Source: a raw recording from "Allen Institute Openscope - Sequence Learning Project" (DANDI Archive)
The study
Head-fixed mice on a running wheel passively watch three 2 s greyscale natural movie clips (A, B, C) while a multi-plane two-photon microscope images four visual cortical areas at two depths each. Random-order sessions come before and after training sessions, in which A-B-C repeats for 50 minutes. The study asks whether cortical neurons come to predict a learned sequence, and whether this is common to several areas.

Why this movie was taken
It is one of many recordings, not chosen for its content, and may be uneventful. It covers A-B-C repeats 113-123 of 500, 11 min into a training session (one earlier on record). Awake male mouse 686381, 123 days old, Cux2-CreERT2;Camk2a-tTA;Ai93(TITL-GCaMP6f); posteromedial visual cortex (PM), 159 µm deep. GCaMP6f in upper-layer excitatory neurons brightens when a cell fires. Left: fluorescence. Right: dF/F against each pixel's median in this clip, black 0% to white +41%. Flickering speckle is noise. 142 frames over 59.32 s, about 0.42 s apart, each averaging 4 raw frames; 1.21 µm pixels; motion-corrected, smoothed. Clips run back to back, with A at -1.2 s, B at 0.8 s, C at 2.8 s, and so on. Mean running speed is 0 except 4 cm/s in 15-18 s.

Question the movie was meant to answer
Which cells, if any, change in brightness, when, and is there any relation to the clips or to running?

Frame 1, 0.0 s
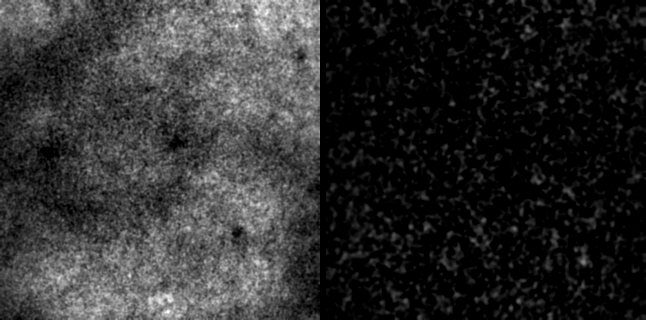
The excitatory neurons of upper layer 2/3 in area PM lie here within a dense felt of their own dendrites and axons, all carrying GCaMP6f. When a cell spikes, calcium enters through voltage-gated channels and its soma brightens quickly, then fades over several hundred milliseconds, so isolated spikes may be lost while bursts should stand out. PM receives input from primary visual cortex and higher-order thalamus, and in other work its activity also varies with arousal and running. After more than a hundred A-B-C repeats in this session, the cells could be responding to image content, adapting to it, or signalling what they expect next; a fixed order alone cannot easily separate these.

At this moment the mouse is still and clip A is just over halfway through. The population looks quiet: neuropil glow dominates, few somata stand out, and a small ring-like profile near the lower edge is probably a cell body with a dim, indicator-free nucleus. Small dark holes are probably vessels passing through the plane, and the broad dim bands probably shadows of vessels above. In dF/F, only one faint, roughly soma-sized patch in the lower right rises slightly above the speckle, too weak to call a response from one frame.

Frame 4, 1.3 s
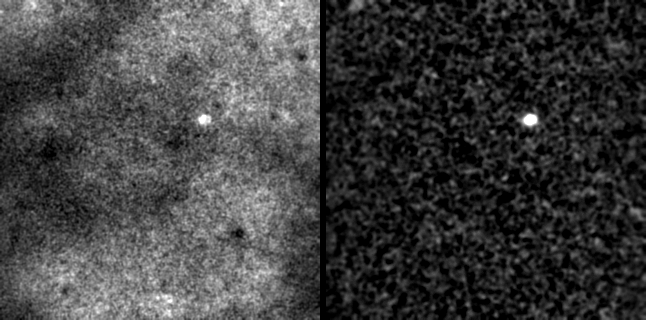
One neuron near the middle of the field fires strongly around the switch from A to B, while its neighbours show no comparable transient. Its site is at most faintly raised at 0.8 s, when B begins. By 1.3 s a compact, soma-sized spot saturates the dF/F scale, so GCaMP6f reports a rise of at least 41%, probably from a burst. Sparse firing like this is typical of layer 2/3, where strong inhibition leaves few cells above threshold. A cell at the upper-left edge and one at the right margin rise weakly with it. With the mouse still, running cannot explain this, but a response to B's opening, late A content, anticipation of B or spontaneous firing all remain possible; recurrence at later B onsets would be informative.

The surrounding neuropil also rises weakly across the field while the fine structure of the plane stays the same, so shared input to dendrites and axons, or leaked screen light, fits better than a change of depth. The faint lower-right patch noted earlier was gone by 0.4 s; it stood well above the speckle, so it may have been the tail of a cell's earlier firing.

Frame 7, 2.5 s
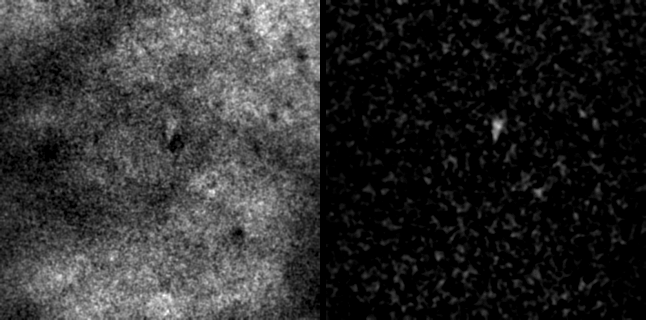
The central neuron's calcium transient is already ending midway through clip B. Its soma is still bright but dimmer at 1.7 s, and only a faint trace remains at 2.1 s. That suits GCaMP6f decay as calcium is pumped out after a brief burst, with no sign of sustained firing through the clip.

Weaker signals follow elsewhere. The upper-left-edge cell peaks at 1.7 s, about 0.4 s behind the central neuron, and an elongated patch, up and to the right of that neuron, is raised at 1.7 and 2.1 s and gone by 2.5 s; its narrow shape suggests a dendrite or the edge of a cell. To the neuron's left, a wedge-shaped patch beside a vessel, faint at 2.1 s, is clear at 2.5 s, late in B, and a soma below the centre is weakly raised then. The wedge could be a tapering pyramidal cell firing, so different cells may be answering successive parts of B.

The neuropil drops across the field at 2.5 s, yet the plane keeps its fine structure, so withdrawal of shared input or a dimmer screen is more likely than a depth shift. The mouse is still, so running explains none of this.

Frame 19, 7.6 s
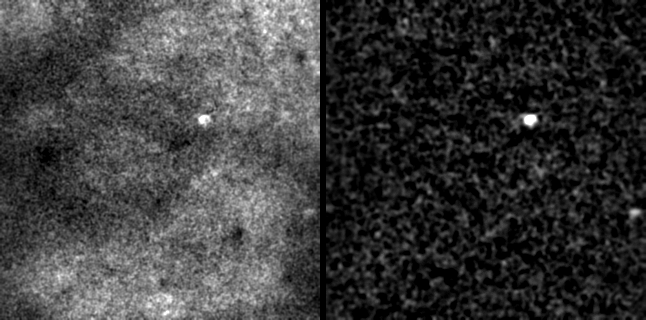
Different neurons take turns, with near silence between: PM passes activity from C-opening cells to A-opening cells and then to a group at the turn to B. At 2.9 s, as C begins, a soma close above the central site is very bright, while an upper-field neuron is rising; that one saturates the dF/F scale at 3.4 s and is gone by 4.2 s, compatible with calcium clearance after a short burst. Just after A begins, at 5.0 s, weaker patches appear near the centre and one at the right margin; none persists at 5.9 s.

The main event is at the turn to B. A central soma is already raised at 6.7 s and saturates at 7.2 and 7.6 s, at the same place as the neuron that fired around the previous B onset, six seconds earlier. At 7.2 s, 0.4 s into B, a second soma below it and two cells near the right side fire with it, then fade by 7.6 s, so B's opening recruits a group and not one cell. Shared timing suggests common drive. It could be late A or early B content, or anticipation of B; 0.4 s averaging cannot separate these, and one repeat could be chance. Running is absent. The weak field-wide rise at 7.6 s is far smaller than these cells' signals.

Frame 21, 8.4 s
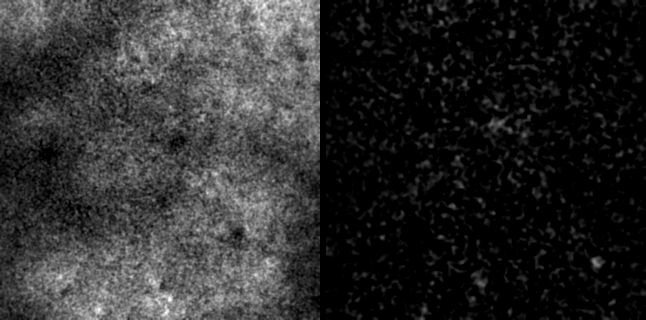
Activity moves on through clip B as another neuron takes over. The central neuron, saturated at 7.6 s, leaves only a faint trace by 8.0 s, while a soma in the lower part of the field, beside the ring-like cells, saturates the dF/F scale. That second cell also falls to a weak patch by 8.4 s, when a dimmer, roughly soma-sized patch appears to its right. These are probably brief bursts, each followed by calcium clearance within about half a second.

The neuropil also dips across the field at 8.4 s, 1.6 s into B, almost the same phase as the dip at 2.5 s. As then, a patch left of the central neuron is raised, though fainter. The plane keeps its fine structure, so a depth shift is an unlikely cause; a cell beside the vessel that fires late in B, over a clip-locked fall in neuropil input or screen light, fits better. The mouse remains still.

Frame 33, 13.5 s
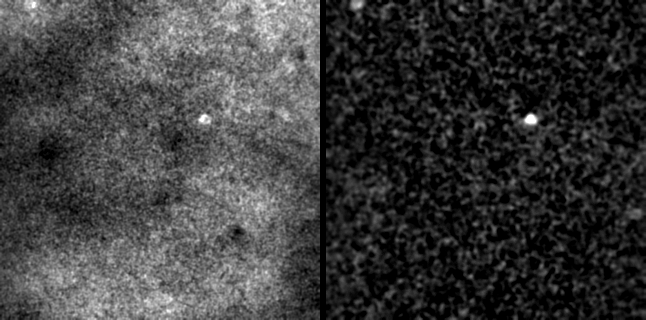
The central neuron fires again early in clip B, for the third B in a row. Its soma is undetectable at 12.6 s but saturates the dF/F scale by 13.0 s, 0.2 s into B, with weaker upper-right and right-margin cells that also joined it at the previous B. Locking to the sequence is now more likely than spontaneous firing, though early B content, late A and anticipation remain open.

Other neurons fire briefly after clip changes. At 9.3 s, 0.5 s into C, one in the upper field and one at the lower edge brighten strongly, then vanish by 10.1 s; the upper one is probably the cell seen early in the previous C. At 10.9 s, as A begins, a dimmer soma about one cell width from the central neuron rises with a lower-right cell, both of which return from A's previous opening. At 11.4 s, 0.6 s into A, a soma well below the centre fires more strongly.

The neuropil rises at 9.3, 10.9 and 13.5 s, soon after clip changes, and falls at 10.1 and 12.6 s, later in clips. This timing makes visually driven input to dendrites and axons plausible, though leaked screen light could contribute. The mouse remains still.

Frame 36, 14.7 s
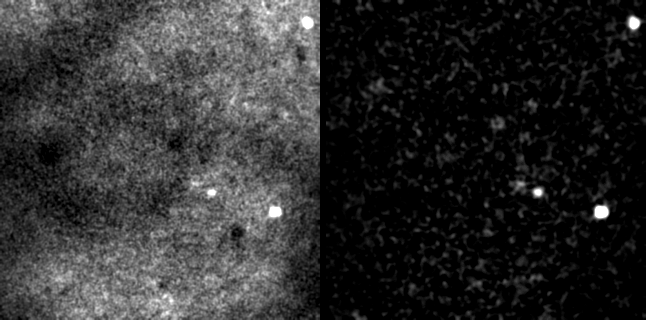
Several separate PM neurons fire together as clip B ends, the broadest activity so far. The central neuron has faded to a trace by 13.9 s, while a lower-field neuron brightens, strengthens at 14.3 s and is only a trace by 14.7 s. Its place and mid-B timing match the cell that followed the central neuron in the previous B, so the two may form a repeating order.

Two neurons right of centre begin rising at 14.3 s, before C starts at 14.8 s, and are very bright by 14.7 s. A third, in the upper right corner, joins abruptly at 14.7 s. The neuropil meanwhile dips, as in earlier late-B periods, so leaked light or a field-wide brightening cannot explain these transients.

Late B content or anticipation of C is possible for the cell nearer the centre, which was weakly raised late in the first B, but no comparable group appeared late in the two previous Bs. Arousal is another candidate for the group: running is recorded from about 15 s, and in other work cortical state often shifts before locomotion. Coincidence remains possible.

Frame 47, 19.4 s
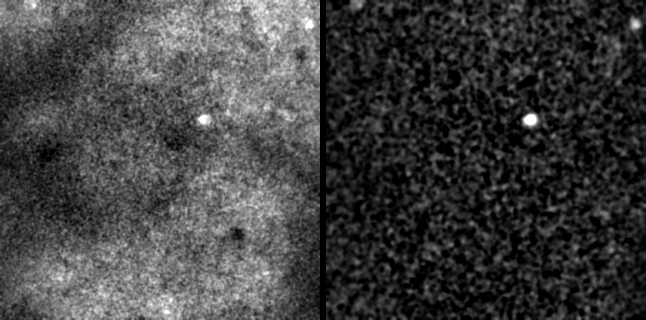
The population is at its most active during the running bout: in 15-18 s about seven cells are raised in each frame, against about one to three in any earlier 3 s period. An upper-field neuron fires at 15.1 s, 0.3 s into C, probably the cell seen early in the two previous Cs. The upper-right-corner and lower-right cells stay raised across C into A, too long for one burst's decay, so they probably kept spiking. A left-margin cell is strong from 16.0 to 16.8 s. At 17.2 s, 0.4 s into A, two adjacent cells near the centre saturate with one at the right margin, cells that rose weakly at earlier A openings, and the deeper soma below them fires too. About a dozen scattered cells are raised at 17.7 s; by 18.5 s nearly all are silent.

Running could have enlarged these responses. In V1 activity tends to rise with running, but in PM during visual stimuli it more often falls on average, with individual cells going either way (PMC8967903). One bout cannot establish an effect, and brain motion could contribute.

After the run the central neuron fires in a fourth B, already bright at 18.9 s and saturated at 19.4 s, with two upper-right cells. The neuropil again falls late in A and rises early in B.

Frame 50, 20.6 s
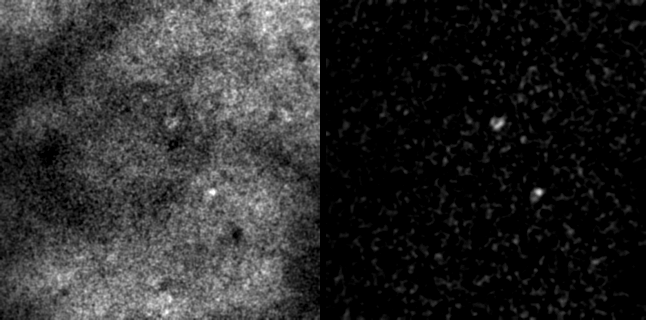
The PM population again moves activity from cell to cell through clip B, without the broad group seen before the previous C. The central neuron, saturated at 19.4 s, leaves only a trace by 19.8 s. The upper-left-edge cell, weak at 19.4 s, becomes strong at 20.2 s, 1.4 s into B, when another neuron fires at the lower edge. That lower one lies some 70 µm from the cell that followed the central neuron in the two previous Bs, so mid-B recruits different cells on different repeats. Both are gone by 20.6 s, when a compact soma below the central site brightens; it sits where a member of the 14.7 s group fired, at almost the same phase.

The patch left of the central neuron also returns at 20.6 s, as late in the earlier Bs. Its crescent outline suggests a soma with a dim nucleus, and the plane keeps its fine structure, so a cell responding late in B is more plausible than a depth shift, although the neuropil dips at the same time.

The mouse is still. One member of the 14.7 s group thus probably follows late B itself, while the absence of the others leaves pre-running arousal or coincidence more likely for them.

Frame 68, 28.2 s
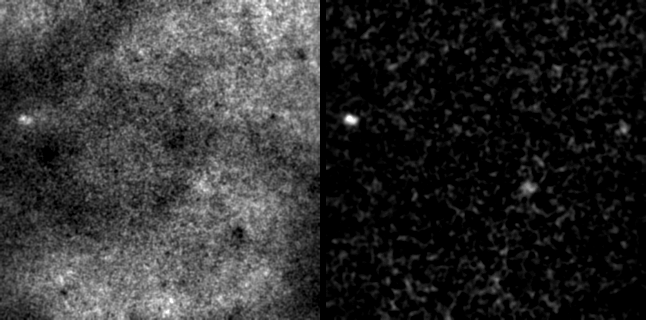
The sparse sequence of activity repeats with the mouse still, and the central neuron joins in for a fifth B in a row: it is raised at 24.8 s and saturates at 25.2 and 25.7 s, with the lower soma, upper-right and right-margin cells that fired beside it in the second B. B's opening therefore has a recurring group.

At 23.1 s, 0.3 s into A, two cells beside the central one and one at the right margin fire together, the set seen at 5.0 and 17.2 s, so adjacent neurons mark different moments. Another close neighbour is bright at 26.9 s, just after C begins, as at 2.9 and 21.0 s. The upper-field and lower-edge cells follow at 27.3 s. Early C content is enough to explain these, though firing begun in late B is not excluded.

A left-margin neuron fires strongly at 27.8 and 28.2 s, from 1.0 s into C. If it is the cell active from 16.0 s, also in later C, its earlier firing need not have depended on running.

No soma stands out strongly at 21.9 s, and neuropil is again low late in A (24.4 s) and higher early in A and B, supporting clip-locked input, though screen light remains possible.

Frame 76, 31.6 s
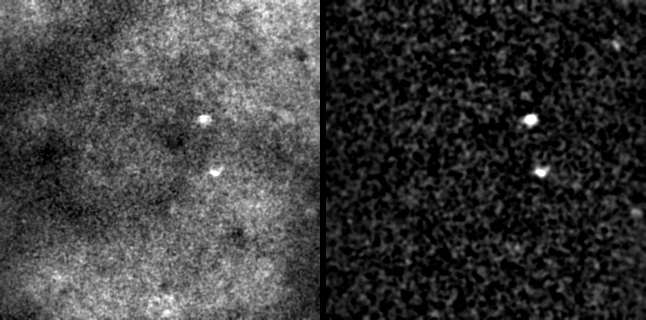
PM goes from a faint A-opening group to strong coordinated firing across the switch from A to B. The left-margin neuron's late-C transient leaves a trace at 28.6 s and is gone by 29.4 s. At 29.0 s, 0.2 s into A, the central pair and the right-margin cell rise only weakly, so the usual A group is present but small; no soma stands out from 29.4 to 30.3 s.

By 31.1 s, 0.3 s into B, four separate neurons are bright: two right of centre, one in the upper right and one at the right margin. At 31.6 s the pair still saturates the dF/F scale, while the other two are much weaker, so the pair probably fired more or for longer. The upper of the pair lies at the central neuron's site, making this its sixth B, and all four occupy the places that fired together at 7.2 and 25.2 s. This is a recurring ensemble whose members vary in strength. Near-simultaneous onset suggests shared drive, from B's first images or anticipation of them; with no running, locomotion is not needed for such a group.

The neuropil is higher early in B, as before. It also rises briefly at 29.0 s as A opens and is low again by 29.4 s, so A's rise is shorter than B's.

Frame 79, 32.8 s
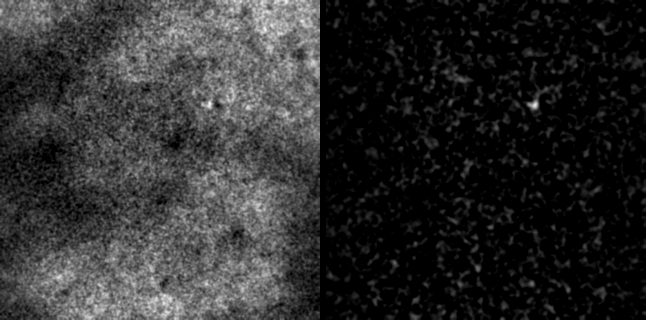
The grouped firing early in B collapses, and PM ends the clip almost silent. Both cells of the bright pair keep only a faint trace by 32.0 s, and the lower one's is gone by 32.4 s. Both probably fired a brief burst around B's opening and then cleared their calcium, as GCaMP6f can report within one or two 0.4 s steps.

A lower-field neuron rises weakly at 32.0 s, 1.2 s into B, persists at 32.4 s and is gone by 32.8 s. Its timing and place fit the cell that followed the central neuron in the second and third Bs, but the response is much smaller, so any repeating order varies in strength.

At 32.8 s, as C begins, a small patch appears above the upper neuron's site. It lies where a soma brightened just after C began at 2.9 and 26.9 s, so it is probably that C-opening cell starting to fire. The neuropil again falls through late B. The still mouse shows no broad late-B group, further weakening clip content alone as the cause of the 14.7 s event.

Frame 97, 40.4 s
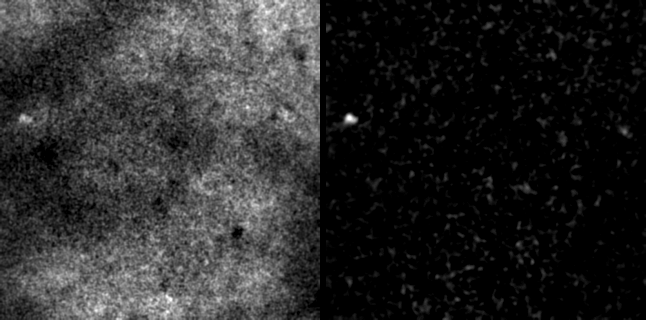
PM's sparse sequence continues with the mouse still, and several cells return at the phase of the clips where they fired before. The upper-field neuron saturates at 33.2 s, 0.4 s into C. At 34.9 s, just after A begins, the lower of the two adjacent A-opening cells near the centre is very bright, its partner and the right-margin cell moderate; a ring-shaped lower-right soma follows, moderate at 35.3 s and strong at 35.8 s, 1.0 s into A. So A, like B, is passed from cell to cell.

The central neuron fires in its seventh B, raised at 37.0 s and near the top of the dF/F scale at 37.4 s, but only a trace at 37.9 s. The upper-left-edge cell rises with it at 37.4 s and a soma below the centre follows at 37.9 s, as late in earlier Bs. A compact soma saturates at 39.1 s, 0.3 s into C, at the site of the small patch at 32.8 s. The left-margin neuron is bright at 40.4 s, 1.6 s into C, a third strong event in later C, again without running.

Neuropil is low late in A and C (34.1, 36.6, 40.4 s) and higher at 37.9 and 39.1 s, so clip-locked input still fits, as does screen light.

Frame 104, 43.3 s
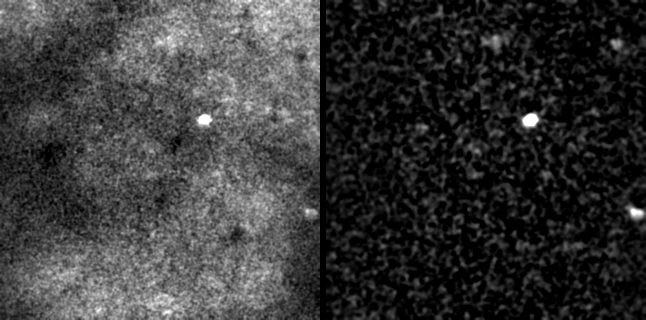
PM passes from A's opening group through near silence to a compact group at the turn to B, with the mouse still. The left-margin neuron's late-C transient is only a trace by 40.8 s. At 41.2 s, 0.4 s into A, two adjacent cells near the centre and one at the right margin brighten moderately, matching the set at 23.1 s. At 41.6 s, as they fade, a soma high in the field fires alone; it is only a weak patch by 42.1 s.

The soma rising at 42.9 s and saturating at 43.3 s is the central neuron, now in its eighth B in a row. It sits about one cell width from the upper A-onset cell, so close neighbours mark different clips. Its rise is already visible in the frame at B's start, but that frame averages 0.4 s and may extend past the switch, so it cannot tell a fast answer to B's first images from late A content or anticipation.

An upper-right cell and another right-margin cell also rise, resembling the 31.1 s group. Neuropil stays low at 42.9 s and rises by 43.3 s, after the soma, so general brightening cannot explain its onset.

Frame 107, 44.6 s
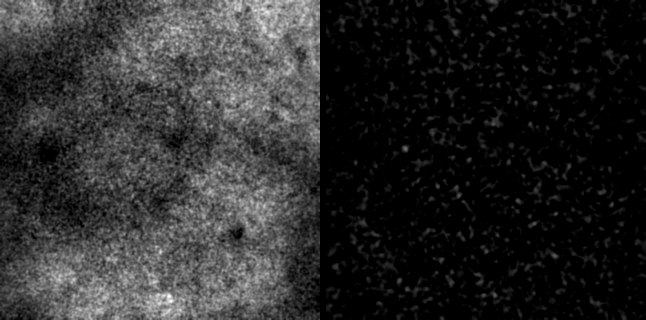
PM's brief group at the turn to B ends within about a second, and the cells are nearly silent again before C, with the mouse still. The central neuron drops from saturation to a clearly dimmer spot by 43.8 s and is undetectable by 44.2 s, while the right-margin and upper-right cells have all but gone at 43.8 s. Their firing was therefore probably one short burst around B's opening, not a response maintained by the clip.

At 44.2 s, 1.4 s into B, a soma low in the field, beside the ring-like cells, brightens and is gone by 44.6 s; the upper-left-edge cell is weakly raised with it. Place and timing fit the cell that followed the central neuron in several earlier Bs, supporting a repeating but variable order; each cell could simply prefer different images in B.

The neuropil falls sharply at 44.6 s, 1.8 s into B, as late in earlier Bs. Withdrawal of clip-locked input fits, though lower screen light could contribute. No group anticipates C.

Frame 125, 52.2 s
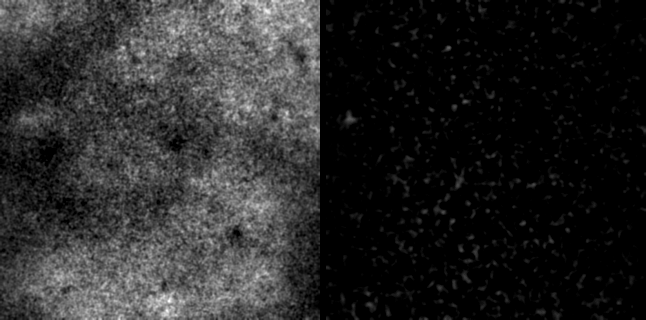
The A-onset group returns with the mouse still, and other cells follow at their usual phases. The lower-right soma fires first, at 46.7 s, about when A begins. At 47.1 s, 0.3 s into A, the two adjacent cells near the centre saturate and the right-margin cell rises with them, matching the sets at 23.1 and 41.2 s, while the lower-right soma is already dimming. Such co-activation suggests shared drive with staggered timing. All are silent by 48.4 s.

The central neuron fires in its ninth B, absent at 48.8 s, saturated at 49.2 s and nearly gone at 49.6 s, so this burst was brief. The upper-left-edge cell follows at 49.6 s and the lower-field cell at 50.1 s, the order seen in several earlier Bs.

C's opening has its own pair. The upper-field neuron is strong at 45.4 s and saturates at 51.3 s. A compact soma beside the central site, active at 39.1 s, fires at 45.0 s and saturates at 50.9 s, about 0.1 s into C; a frame averages 0.4 s, so a fast response to C could explain that, and anticipation is not shown. The left-margin neuron again rises late in C at 52.2 s, weakly.

Neuropil is again low late in clips (48.4, 52.2 s) and higher early in A and B.

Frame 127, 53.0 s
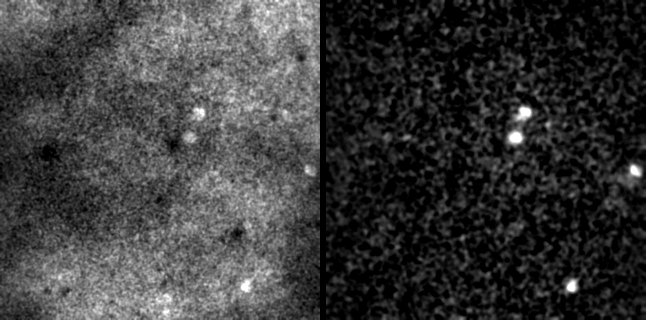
The A-onset group fires again, with the mouse still, but its members do not start together. The lower-right soma, probably the one active at earlier A onsets, is already bright at 52.6 s, about 0.2 s before A begins, while the neuropil is still low. A weaker patch below the centre rises with it and is gone by 53.0 s. By then, 0.2 s into A, the two adjacent cells near the centre and the right-margin cell have gone from undetectable to saturating, as at 47.1 s but now in consecutive A's.

The lower-right cell's early start suggests drive from late C or anticipation of A, although averaging blurs its lead. The other three could be answering A's first images, since cortical latency plus GCaMP6f's rise can fit within 0.2 s, but anticipation is not excluded. Their shared onset again points to common input.

The left-margin neuron's late-C transient persists faintly at 52.6 s, then disappears. Neuropil rises at 53.0 s, consistent with clip-locked input or screen light, but these somata rise far more.

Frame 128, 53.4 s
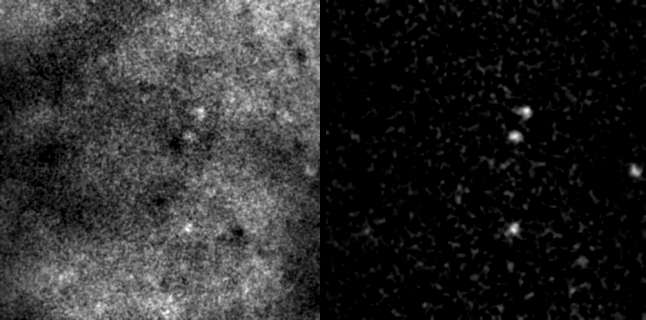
The A-onset group is already winding down 0.6 s into A, and firing passes to another neuron, with the mouse still. The two adjacent cells near the centre and the right-margin cell drop from saturation but stay clearly raised, as expected when calcium clears after a brief burst. The lower-right soma, which started first, is now undetectable, so the group also ends in a staggered order.

A soma well below the central pair, almost silent at 53.0 s, brightens strongly while the others fade. It lies where a soma fired at 11.4 and 17.2 s, also about 0.5 s into A, so it is probably answering slightly later images in A. It lies some 50 µm from the patch seen below the centre at 52.6 s, and so is a different cell.

The neuropil falls sharply across the field, at the same phase of A as the low level at 29.4 s, so a brief A-onset input is plausible, though screen light could contribute. The plane keeps its fine structure, so a depth shift explains neither this fall nor the lower-right cell's loss, and it could not easily explain the new soma's strong rise.

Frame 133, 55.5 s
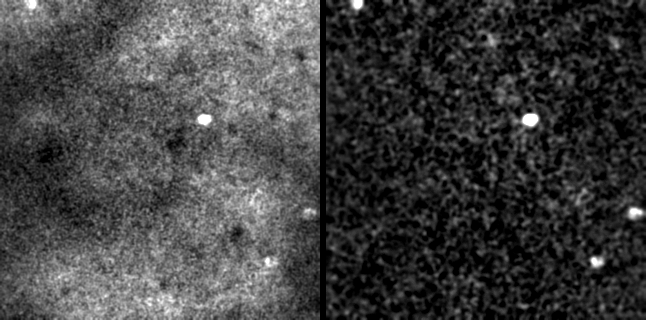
The central neuron fires strongly as B opens, in the tenth B, leading a group that includes familiar early-B cells, with the mouse still. It is undetectable at 54.7 s but saturates at 55.1 s, 0.3 s into B, together with weaker upper-right and right-margin cells, a set resembling the 43.3 s group. With no rise visible just before the switch, a rapid response to B's first images is sufficient, though anticipation is not excluded.

The group then changes. By 55.5 s the upper-right cell has faded to a trace, while the upper-left-edge cell, also active at about this phase in the previous B, and a lower-right soma have joined. The central soma stays saturated, suggesting a larger or longer burst than at 43.3 s. Neuropil rises most clearly at 55.5 s, after the central soma.

Earlier, A's firing had ended with another lower-right soma at 53.9 s, about a cell width or two from the B cell, before near silence at 54.3 and 54.7 s. Close neighbours again mark different clips.

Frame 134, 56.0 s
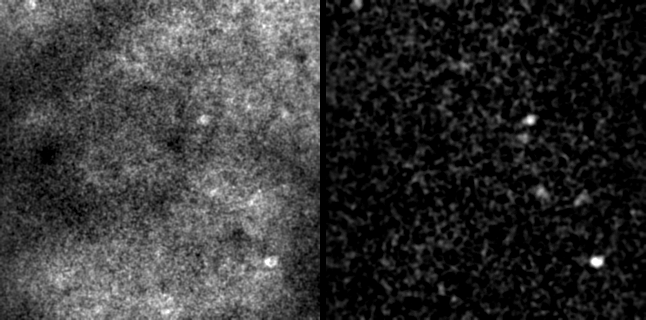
PM's early-B group is ending, and firing passes to a lower-right neuron 1.2 s into B, with the mouse still. That soma, moderately raised at 55.5 s, now saturates the dF/F scale, and its ring-like fluorescence fits a cell body with a dim nucleus. It probably kept spiking while the others stopped, so its drive comes later in B than the central neuron's.

The central neuron is clearly dimmer but still visible, as expected for calcium clearing after a larger burst. The upper-left-edge cell keeps only a trace and the right-margin cell has almost vanished, so their bursts were shorter or smaller.

Three weak patches appear: one just below the central neuron, one further down and one to its right, where a faint outline was already present. The middle one could be the cell below the centre seen at 37.9 s, at a similar phase of B. The background dF/F falls as these patches rise, so general brightening cannot explain them, though a small depth shift could.

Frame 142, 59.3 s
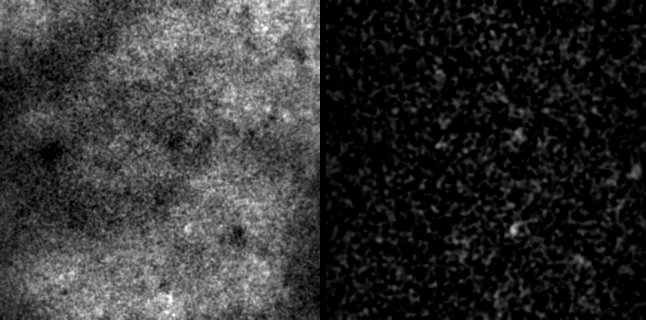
PM's activity moves on through late B and C, then ends with only a weak A-onset group, the mouse still. At 56.4 s, 1.6 s into B, the soma below the centre saturates beside the still-saturated lower-right cell, so its weak patch at 56.0 s was probably the start of firing. The patch beneath the fading central neuron also strengthens while the neuropil falls, and a small upper-field spot appears.

By 57.2 s, 0.4 s into C, only a trace of the below-centre cell remains. An upper-field neuron, probably the one from earlier C openings, is raised until 57.6 s, and another soma below the centre fires at 58.1 s.

At 59.3 s, 0.5 s into A, a lower soma with a dim nucleus rises moderately, probably the cell from the same phase of the previous A. Faint central and right-margin patches suggest the usual A group, far weaker than at 53.0 s.

Overall, sparse firing recurs at particular clip phases, variably and without needing running. The fixed order still cannot separate image responses from prediction.

